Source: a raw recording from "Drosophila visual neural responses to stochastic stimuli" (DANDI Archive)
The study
The authors image neurons of the motion-detection circuit in the optic lobe of living fruit flies during visual stimulation. They change ion channel expression in single cell types and ask how the timing of excitatory and inhibitory inputs relates to the speed tuning of motion detection. Mi1 is one of the excitatory medulla inputs to T4, the direction-selective cells for light edges.

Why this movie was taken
It is one recording of many, collected to measure activity in manipulated cell types; this excerpt was not chosen for any event. The fly (female, Drosophila melanogaster) expresses the bacterial sodium channel NaChBac in Mi1; other flies in the set overexpress the potassium channel slowpoke in Mi1. Mi1 axons carry GCaMP6f (brighter when calcium rises; 930 nm excitation). One greyscale fluorescence panel, enlarged 2x; scale not recorded. The clip runs 0 to 59.69 s, 195 frames, each averaging 4 raw frames (about 0.31 s per frame at the stated 13 Hz; a series header says 3 Hz, taken to be an error). Visual stimuli were used in the session, but what was shown during this clip and when is not stored. Stored frames appear already motion-corrected, so black margins or jumps may occur; no bleaching correction; 1 px smoothing, fixed contrast. Horizontal stripes or uniform background flicker are probably stray stimulus light.

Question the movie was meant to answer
Does calcium fluorescence in NaChBac-expressing Mi1 axons change over the clip, and if so where, when and how fast?

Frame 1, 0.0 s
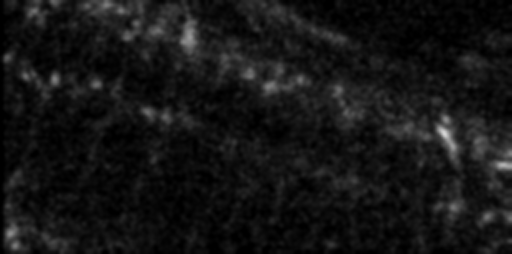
Mi1 neurons carry light-increment signals through the fly's medulla, one cell per column, so an array of them samples the visual field point by point. In other work, light inhibits L1, and its reduced glutamate release lets Mi1 depolarise; calcium then enters Mi1's axon terminals in layer M10 and drives acetylcholine release onto T4 dendrites. T4 compares this excitation with differently timed inputs to detect motion direction. Here Mi1 also expresses NaChBac, a voltage-gated sodium channel that inactivates slowly, which could amplify or prolong depolarisation and so shift the timing T4 receives. GCaMP6f reports the resulting calcium, though its own decay over hundreds of milliseconds blurs fast events.

Most labelled Mi1 processes are dim at the start, with patches and puncta lined up in bands, probably arbors of neighbouring columns within medulla layers; which layers cannot be told from this frame. One short, slanted neurite stands out and continues faintly toward a patch in a deeper or shallower band, as an axon running along a column would. It may hold more calcium, express more indicator or simply lie better in focus. The thin bar at the field edge could be stray stimulus light. A single frame cannot separate rest from activity, so this sets the reference.

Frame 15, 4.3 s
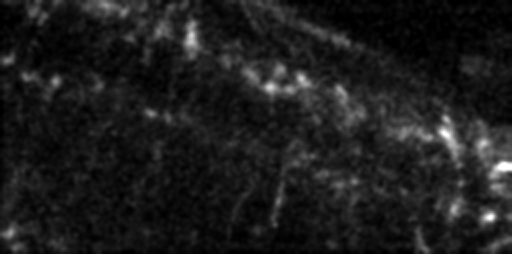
Mi1 columns from the slanted neurite's end to mid-array probably begin a shared calcium rise at about 3.4 s, after a smaller event confined to the end columns. The neurite and the inner-band patch beneath it brighten between 0.9 and 1.8 s, while mid-array arbors barely change, and both fade by 2.8 s. From 3.4 s the neurite, its neighbour and nearby inner-band puncta brighten; by 4.3 s mid-array puncta in the outer band, the inner-band chain and thin processes running inward have followed, as calcium loading whole cells would produce. Puncta at the opposite end do not brighten, which argues against a general change in excitation.

The unlabelled background begins to flicker from about 3 s, which fits stray light from a visual stimulus, so light-driven depolarisation is a good candidate although the stimulus record is missing. The end columns may lead because of where their receptive fields lie. NaChBac's role cannot be judged without control cells. The bar at the edge brightens with these columns, so it is more likely a labelled process than stray light.

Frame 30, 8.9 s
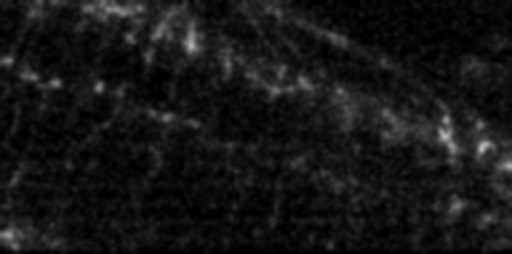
Mi1 columns from the slanted neurite's end to mid-array keep raised calcium for about five seconds and then lose it together, probably a sustained response to visual stimulation. Outer-band arbors, the inner-band chain and processes running inward all stay above their starting level through 8.3 s, with faster fluctuations on top: the neighbour is strong from 6.8 s and the slanted neurite peaks near 7.4 s. From 8.6 s they decline, mid-array almost to its starting level by 8.9 s and the neurite more slowly. Calcium clearance and GCaMP6f decay would give such a fall once drive ends.

Background flicker, which fits stray stimulus light, is strongest within the same few seconds. Puncta at the opposite end hold nearly steady, so those columns probably saw little of whatever drove the others. Fine neurites there come and go between frames, so small depth shifts probably add to single-frame swings, but they would not easily keep several layers bright together for five seconds. NaChBac could prolong such a response, though that is a guess.

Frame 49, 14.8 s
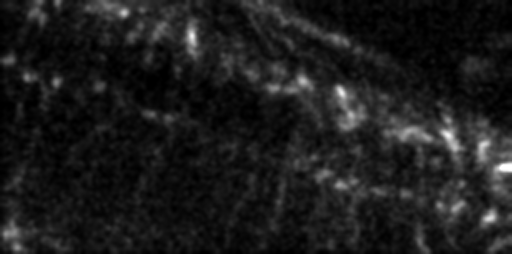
Mi1 columns from mid-array to the slanted neurite's end rest for several seconds and then begin a second shared calcium rise, about eleven seconds after the first. They reach a low near 10.2 s. The slanted neurite then brightens alone with the patch beneath it, peaking at 11.4 s while mid-array arbors stay dim, so one column or a few can be active without the rest. From 13.5 to 13.8 s mid-array arbors start to gain, and by 14.8 s the outer band, a chain of inner-band puncta and thin processes running inward are all bright, as whole-cell depolarisation would produce.

The background flicker that accompanied the first rise resumes at about 13.5 s, which supports repeated visual stimulation as the cause, although the stimulus is not recorded. The view at 14.2 s is dimmer everywhere, including the opposite end, and is probably disturbed by movement. Opposite-end puncta show no matching rise, so the response remains limited to these columns. The recurrence suggests stimulus timing, and does not itself show an effect of NaChBac.

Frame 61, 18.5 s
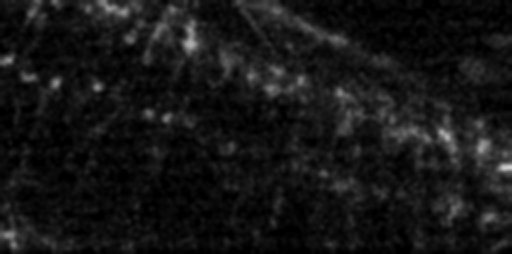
Mi1 columns from mid-array to the slanted neurite's end hold a second calcium response for about three and a half seconds at full strength and then drop out together, probably when visual drive stops. Outer-band arbors are brightest near 15.7 s. The end columns fluctuate more, with peaks at 15.7 and 17.2 s and a dip at 16.0 s, but the inner-band chain stays well above its resting level throughout. Between 18.2 and 18.5 s both bands dim in one step, mid-array losing most of its gain within 0.3 s. GCaMP6f decay allows a fall that fast if calcium clears promptly.

Background flicker, probably stray stimulus light, runs through this interval, which supports a light-driven response over movement alone. Swings within the response are shared along the active columns but much less by puncta at the opposite end; a varying stimulus could cause that, with small depth shifts adding to single frames. The prompt end gives no sign that NaChBac prolongs calcium after the drive is removed.

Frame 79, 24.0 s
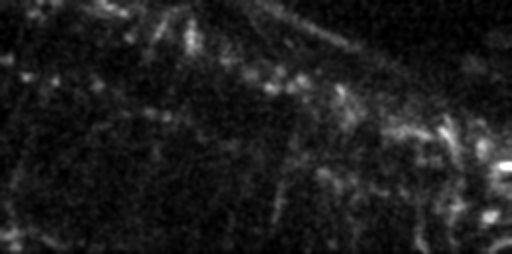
Mi1 columns from mid-array to the slanted neurite's end stay quiet for about five seconds and then begin a third shared calcium rise, close to ten seconds after the second. From 18.8 s their outer-band arbors, inner-band patches and inward-running processes remain dim, and the background flicker stops. A small gain at 23.1 s falls back; then between 23.7 and 24.0 s both bands and the processes running inward brighten together as the flicker returns, as expected if visual stimulation depolarises whole cells.

During the quiet period one inner-band punctum at the opposite end behaves differently: it brightens from 19.4 s to a sharp peak at 20.0 s, nearly doubling, and is largely back by 20.6 s. Inner-band puncta a little further along the row hardly change, so a brief local calcium event in one Mi1 cell is likelier than a depth shift. The regular ten-second spacing also makes a broad calcium rise the better reading of 14.8 s. Fine neurites still change between frames, so focus may alter the apparent size of these steps.

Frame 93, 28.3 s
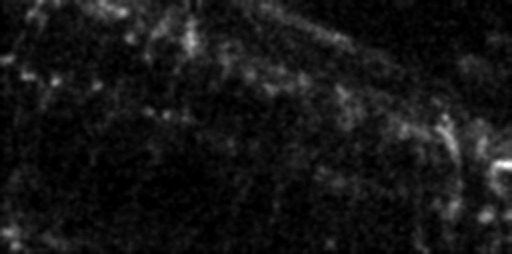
Mi1 columns from mid-array to the slanted neurite's end sustain their third calcium response for about four seconds, with dips and peaks on top, and it weakens at the close. The neurite is strong at 24.3 s, its neighbour from 26.2 to 26.8 s and an outer-band arbor toward mid-array at 27.1 s, so neighbouring columns do not follow one exact course. Most dip at 25.5 s. Through these changes both bands and the processes running inward stay above their resting level until about 28.0 s. Receptive fields sampling different parts of a changing stimulus would give such differences between columns.

Background flicker again spans the response, which fits visual drive. By 28.3 s the inner-band chain and inward processes are nearly at rest, while the neurite remains fairly bright as a longer strand reaching toward the inner-band patch, probably one axon crossing both bands. Its altered outline shows that focus or position shifts a little between frames, so the size of individual peaks is uncertain, though the sustained response does not depend on one peak.

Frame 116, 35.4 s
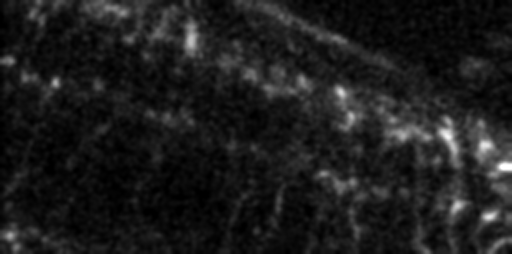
Mi1 columns from mid-array to the slanted neurite's end rest for nearly five seconds and then begin a fourth shared calcium response at about 33.5 s, keeping a cycle of roughly ten seconds. From 28.6 to 32.9 s both bands and the inward-running processes stay dim, apart from a weak gain in the neurite and nearby arbors at 31.4–31.7 s. The rise then starts at 33.2 s and is strong by 33.5–33.8 s in the neurite, the inner-band chain and the processes running inward. It dips at 34.2 s, returns by 34.8 s and is stronger still at 35.4 s.

The background flicker is absent in the quiet period and returns by about 33.8 s, so renewed visual stimulation explains the timing better than a slow tilt of the brain. Puncta at the opposite end stay visible throughout and dim only slightly in the response. That could reflect weak suppression of columns outside the stimulus or a little movement. The multi-second low is then simply the interval between responses, and shows no prolonged calcium that could be assigned to NaChBac.

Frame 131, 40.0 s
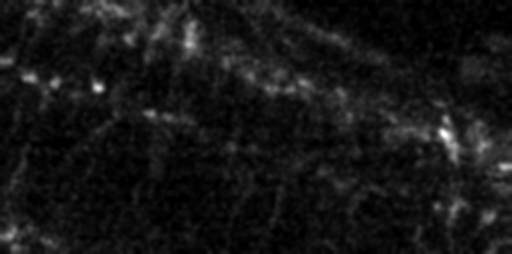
Mi1 columns at mid-array end their fourth calcium response while the slanted neurite's columns stay active for about two seconds more. The neurite, its neighbour, outer-band arbors and the inner-band chain are bright together until 37.5 s and drop at 37.8 s. Mid-array and the inner chain then decline toward rest, and the background flicker stops at about 38.2 s. The neurite, its neighbour and the arbor beside them instead recover and remain bright through 39.7 s, easing by 40.0 s. Calcium outlasting the stimulus in a few columns, or separate spontaneous activity there, would produce this; NaChBac could favour either, but that is a guess.

At 39.4 s a thin strand joins the neurite to the inner-band patch beneath, supporting the idea of one axon crossing both bands. Toward the opposite end, one inner-band punctum brightens strongly from 39.4 to 40.0 s, with a weaker gain in a second. The image hardly shifts sideways and other puncta nearby change much less, so this is probably a local calcium event, like the one at 20.0 s.

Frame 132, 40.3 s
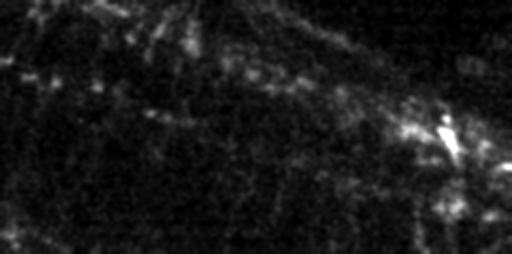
Calcium probably jumps in the slanted neurite's columns within one 0.3 s step, without the broader response seen along mid-array. The neurite saturates along most of its length, the outer-band arbor beside it roughly doubles, and the inner-band patches beneath do likewise. The neighbour gains clearly too, though it stays far less bright. A process running inward beyond the inner band also brightens. Loading of both bands and the process between and beyond them is what depolarisation of whole Mi1 cells would produce, and GCaMP6f can rise this quickly.

Mid-array arbors gain little, and this jump comes about two seconds after the background flicker ended, so it is probably local or spontaneous activity instead of a response to the repeated stimulus. The image is almost unmoved sideways and the opposite end keeps much the same pattern, which weakens a depth shift as the main cause, although a small one cannot be excluded. The opposite-end punctum that brightened by 40.0 s falls now, as a brief calcium event of its own would.

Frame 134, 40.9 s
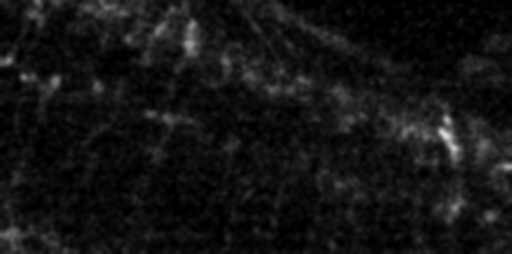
Calcium probably clears from the slanted neurite's columns, whose shared brightness falls within about 0.6 s. The outer-band arbor beside the neurite, the inner-band patches and the process running inward are dimmer by 40.6 s and fade further by 40.9 s. The neurite remains saturated at 40.6 s and then drops sharply, keeping its slanted outline and bead. Saturation could hide an earlier start, so this lag does not show slower clearance in that cell. The pace suits GCaMP6f decay after a brief calcium rise.

Mid-array arbors, which had gained little, change little now, so the event stays local to these columns from rise to fall. The pattern at the opposite end is also largely preserved. Fine oblique neurites there become clearer, so a small focus change may add to the step, but the parts that brightened together also dim together in both bands. Coming outside the periods of background flicker, the event is probably not driven by the repeated stimulus. So quick a fall gives no sign of calcium prolonged by NaChBac.

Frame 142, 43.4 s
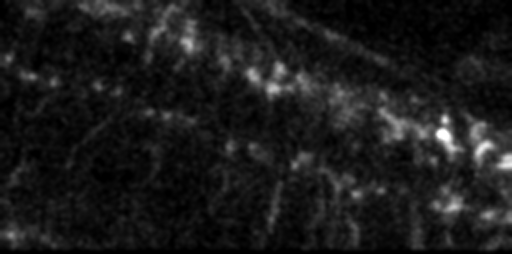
Mi1 columns from the slanted neurite's end to mid-array begin a fifth shared calcium response at 43.4 s, about ten seconds after the fourth began. The neurite first dips at 41.2 s and then brightens with the arbor beside it to a peak at 42.2 s. Mid-array gains much less, so this again looks mainly like activity of the end columns. All are dim by 42.8–43.1 s. Then, in one step, the neurite saturates, its neighbour becomes a bright hook, and mid-array outer-band arbors, the inner-band chain and processes running inward all gain, as depolarised whole cells loading several layers would do.

The repeated timing, with the background beginning to flicker again around 43.4 s, makes a visual response the likeliest cause. The inward-running processes are probably axons loading with calcium, so their appearance does not need a change of depth. Puncta at the opposite end do not gain. The sharper outline of the hook suggests that focus may contribute slightly. One step of 0.3 s is too coarse to show whether NaChBac alters the onset.

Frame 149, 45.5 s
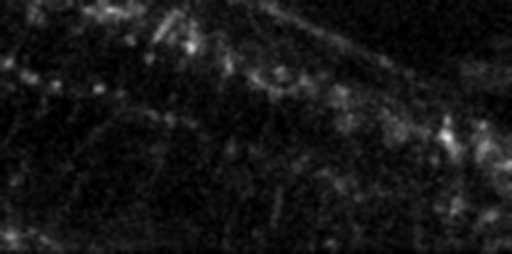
Mi1 columns from the slanted neurite's end to mid-array reach the peak of this calcium response at 44.0 s and then partly lose it, while some drive probably continues. At 44.0 s the neurite saturates and mid-array arbors, the inner-band chain and processes running inward are all at their strongest. An inner-band punctum toward the opposite end, usually unresponsive, also brightens briefly. From 44.3 s the neurite falls, and by 44.9 s it is much dimmer with its slanted outline intact, at a pace GCaMP6f decay allows. The inner-band chain declines only partway and is still above rest at 45.2 s, so the response is weaker but not over.

The background still flickers in this interval, which fits continuing visual stimulation whose strength or pattern has changed. At 43.7 s the whole image slips sideways, which probably explains why the process at the field edge vanishes in that view; the missing bar is therefore poor evidence for a depth change. Saturation hides the true peak, so neither a decay rate nor any prolongation by NaChBac can be read here.

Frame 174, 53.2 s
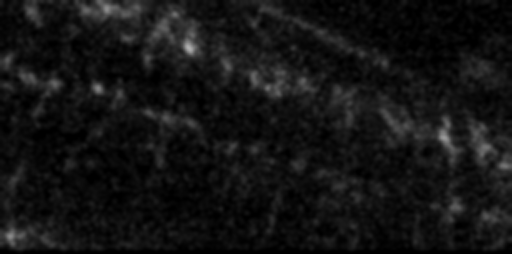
Mi1 columns from mid-array to the slanted neurite's end finish their fifth shared calcium response, after which only the end columns show further events. At 46.2–46.8 s both bands and the inward-running processes brighten together, the neurite saturating at 46.8 s; all then fade, and by 48.0 s mid-array is close to rest. From 48.3 s the neurite, its neighbour and the outer-band arbor beside them rise again to a peak at 49.8 s. The neurite has another brief peak at 52.0 s, with the inner-band patch beneath and the edge process. Mid-array arbors and the inner-band chain show no matching rise, so these later events are probably local or spontaneous.

Background flicker continues until about 48.6 s and is then absent, which separates the shared, probably light-driven response from the local events. The edge process is dim near 49.2 s while the neighbour is bright but joins the neurite at 52.0 s, so individual columns may differ. Small depth shifts probably alter some outlines. By 53.2 s these columns are near their low, with no sign of a lasting NaChBac-driven plateau.

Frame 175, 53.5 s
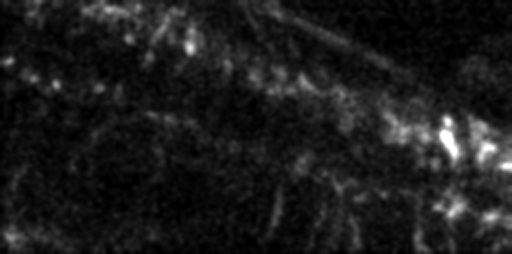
Mi1 columns from mid-array to the slanted neurite's end begin a sixth shared calcium response within one 0.3 s step, about ten seconds after the fifth began. The neurite saturates while keeping its slanted swelling and small bead, and its neighbour, the edge process and the inner-band patches beneath gain with it. Mid-array outer-band arbors and the inner-band chain also rise, though less than the end columns. Several processes running inward beyond the inner band appear in the same step, most simply because calcium rises along the axons of the cells that brighten in both bands.

The onset falls where the ten-second cycle predicts, and flicker of the background is just resuming, so visual drive is the likeliest cause. The image hardly shifts sideways and the opposite-end puncta show no common rise. Weakening of fine oblique neurites there leaves room for a small focus change, but not for one that explains the whole pattern. The end columns were also active on their own shortly before, so their larger gain may mix driven and spontaneous calcium. No NaChBac effect can be read from one step.

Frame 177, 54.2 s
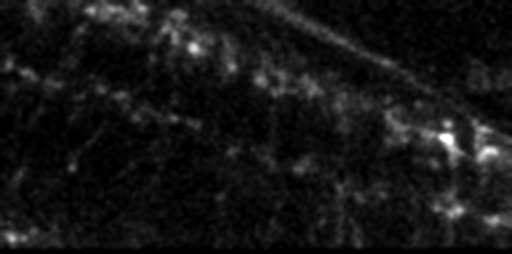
Calcium probably falls in the Mi1 columns that had just brightened, as mid-array and the slanted neurite's end both lose their gain within 0.6 s. The inner-band chain and mid-array arbors are almost back to rest by 54.2 s. The neurite declines in steps: its bead and lower shaft lose brightness quickly, while the swelling between them stays saturated, where clipping hides any early fall. The neighbour keeps its hook and much of its brightness. An incomplete fall in the end columns fits a larger calcium load there, with GCaMP6f decay setting part of the pace.

By 54.2 s the image has also slipped sideways, so the loss of the process at the field edge is not good evidence for a new depth. Oblique neurites at the opposite end become clearer, so a small focus change may contribute to the unevenness. The inward-running processes weaken with the bands, as axons of the same cells would when calcium clears. The response so far is brief, and nothing in it can be assigned to NaChBac.

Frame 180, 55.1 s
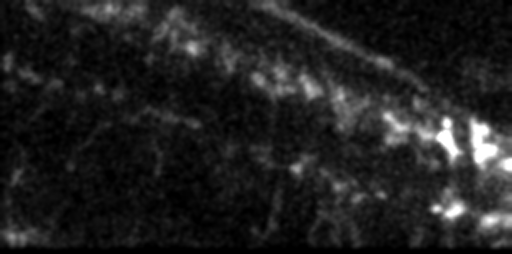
Calcium rises strongly across the Mi1 columns from mid-array to the slanted neurite's end between 54.8 and 55.1 s, as the sixth response resumes after a dip. At 54.5 s most are dim; at 54.8 s mid-array arbors, the inner-band chain and the edge process have begun to recover. By 55.1 s the neurite, its bead and the hooked neighbour saturate over a larger area than at any earlier time, while the inner-band patches and outer-band arbors also gain. Depolarisation of whole cells would load both bands together. The bead, forked shaft and grouped patches keep much the outlines they had at 54.2 s but are far brighter, which favours calcium over a change of depth.

The background is flickering again, so stimulation probably drives the rise. The neighbour shows the greatest change and may be the most strongly driven column here. Puncta at the opposite end stay dim or blur, so slight movement probably affects the size of the jump. A response can be this large for many reasons, including indicator level, so NaChBac's part remains unreadable.

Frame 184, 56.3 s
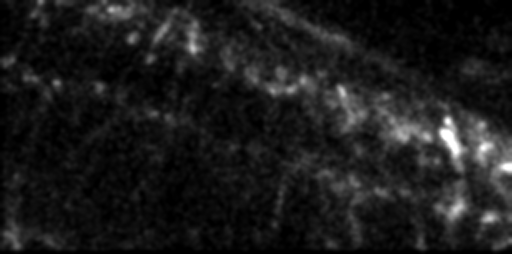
Mi1 columns share continued calcium drive but follow different courses, the neighbour fading while mid-array becomes stronger. From 55.1 to 56.3 s the hooked neighbour declines steadily. The neurite and inner-band patches dip by 55.7 s and recover at 56.0 s, while an outer-band arbor toward mid-array is brighter at 56.0 s than at any earlier time. The inner-band chain remains well above rest throughout. A common clearance would lower all of them, so the response as a whole is sustained while individual columns gain and lose drive.

A visual stimulus that changes across space would do this, since each Mi1 samples one point of the visual field; the continuing background flicker supports it, but the stimulus is not recorded. By 56.3 s the neurite's tail reaches toward the inner-band patch, probably the axon made visible by its calcium. Outlines also change, and the image is slightly displaced at 55.4–55.7 s, so focus and position may exaggerate some differences. Continued brightness is expected while drive lasts, so it is not evidence for calcium prolonged by NaChBac.

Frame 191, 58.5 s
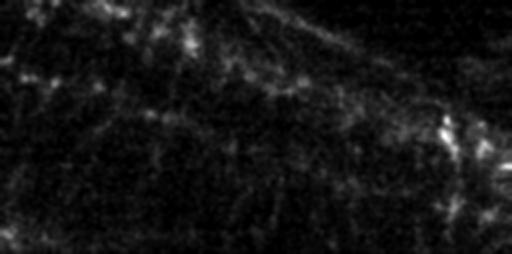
Mi1 columns at the slanted neurite's end sustain calcium until 58.2 s and then drop within one 0.3 s step, together with mid-array, probably as the sixth period of visual drive ends. After a dip at 56.6 s, the neurite, its hooked neighbour and the inner-band patches recover by 56.9 s and remain bright. The neurite and neighbour are strongest at 58.2 s. Mid-array arbors and the inner-band chain weaken after 57.2 s but stay above rest until the same drop, so activity becomes concentrated in the end columns without being confined to them.

By 58.5 s the end columns lose about half their gain and mid-array most of it, all keeping their outlines. The decline comes nearly five seconds after this response began, as in the clearer earlier cycles, and the background flicker is also ending. Removal of drive followed by calcium clearance therefore explains the fall better than a tilt, although an inner-band chain toward the opposite end becomes clearer. The duration fits the likely stimulus, so the sustained brightness cannot be assigned to NaChBac.

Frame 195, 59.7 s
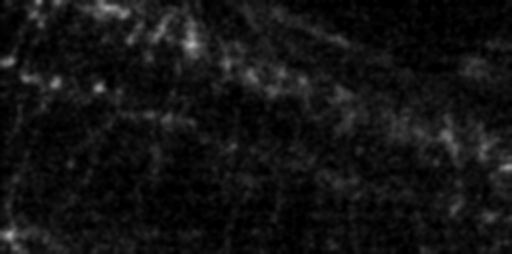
Calcium clears from the Mi1 columns at the slanted neurite's end, which return to rest by 59.4 s. The neurite, its hooked neighbour and the inner-band patches fade together, losing roughly half of what remains in each of the first steps, as GCaMP6f decay after the end of depolarisation would produce. Mid-array arbors and the inner-band chain were already near rest by 58.8 s, and the background flicker has stopped. Puncta at the opposite end change little, and fine neurites there emerge, so any depth change is a minor part of this fall.

The clip ends with these columns dim and no calcium plateau. Across the minute, six shared responses start at about 3.4, 14, 24, 33.5, 43.4 and 53.5 s, a cycle of roughly ten seconds with about four to five seconds of raised calcium in each. Visual stimulation is their likeliest cause. Between them the end columns sometimes act alone, most strongly at 40.3 s. Movement alters single frames, but neither it nor NaChBac is needed to explain the cycle.

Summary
Mi1 neurons relay light increments, one cell per medulla column. In other work, L1 inhibits Mi1 through glutamate, with GABA also shaping the ON response (PMC6845231), and Mi1 excites T4. Here GCaMP6f reports calcium in Mi1 cells that also carry NaChBac, a slowly inactivating sodium channel.

Columns from mid-array to one end, around a slanted neurite, brightened together six times, starting at about 3.4, 14, 24, 33.5, 43.4 and 53.5 s. Each response lasted about four to five seconds, with faster fluctuations, and was followed by a quiet gap. Both bands and the processes running beyond the inner band rose in the same places each time, while the opposite end stayed almost constant. The dark background flickered in the same periods, which fits stray stimulus light. These are therefore probably calcium responses to a visual stimulus repeated every ten seconds. Local events came in the gaps, including the slanted neurite's columns at 11.4, 40.3, 49.8 and 52.0 s and one opposite-end punctum at 20.0 and 40.0 s.

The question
Yes, fluorescence changes, and most of it is probably calcium. In the response periods the responding arbors and axons averaged about 1.4–1.8 times their gap brightness in the displayed images; the opposite end changed by only a few per cent. Shared rises took about 0.3–1 s. At the clearest offsets, 18.2 and 58.2 s, mid-array lost most of its gain in one 0.3 s step and the slanted neurite neared rest within about 0.3–1 s; after 8.3 s its fall took about 1.5 s.

Sideways displacement was on average the same in responses and gaps, and the averaged views show the same structures, so movement does not explain the cycle. Small depth shifts still affect single frames. Saturation, frame averaging and GCaMP6f decay limit the kinetics. A similar ten-second cycle appears in four of five other flies' recordings, two with NaChBac and two with slowpoke, so the cycle itself is not a NaChBac effect. Without stimulus records and unmanipulated controls, NaChBac's effect cannot be judged. NaChBac can cause long depolarisations but can also lower excitability, as in Kenyon cells (PMC12487611).

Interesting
1. Only part of the array responds. Those columns probably look at the stimulated part of the visual field, while one opposite-end punctum is slightly dimmer during responses, which could be weak suppression or movement. The spatial limit is clear; its cause is a guess. Mapped receptive fields with a calcium-insensitive red marker would decide.

2. The slanted neurite's columns act alone between the shared responses. At 40.3 s the neurite, the patches beneath and an inward process brightened with little change at mid-array. Spontaneous activity or calcium outlasting the stimulus could do this, and NaChBac might favour either. I am fairly confident the event is local, much less of its cause. Recording in darkness with and without NaChBac would test it.

3. Processes run beyond the inner band and brighten with it, and a thin strand joins the neurite to its inner-band patch at 28.3, 39.4 and 56.3 s. Mi1 has dendrites in M1 and M5 and axons in M9/M10 (PMC5991427), so the inner band is probably M5, the middle arbor, with the processes leading to the third. Fine neurites outside the outer band could be cell-body fibres, which would make that band M1. The continuity is likely; the layers are inferred. Layer-marker staining would decide.

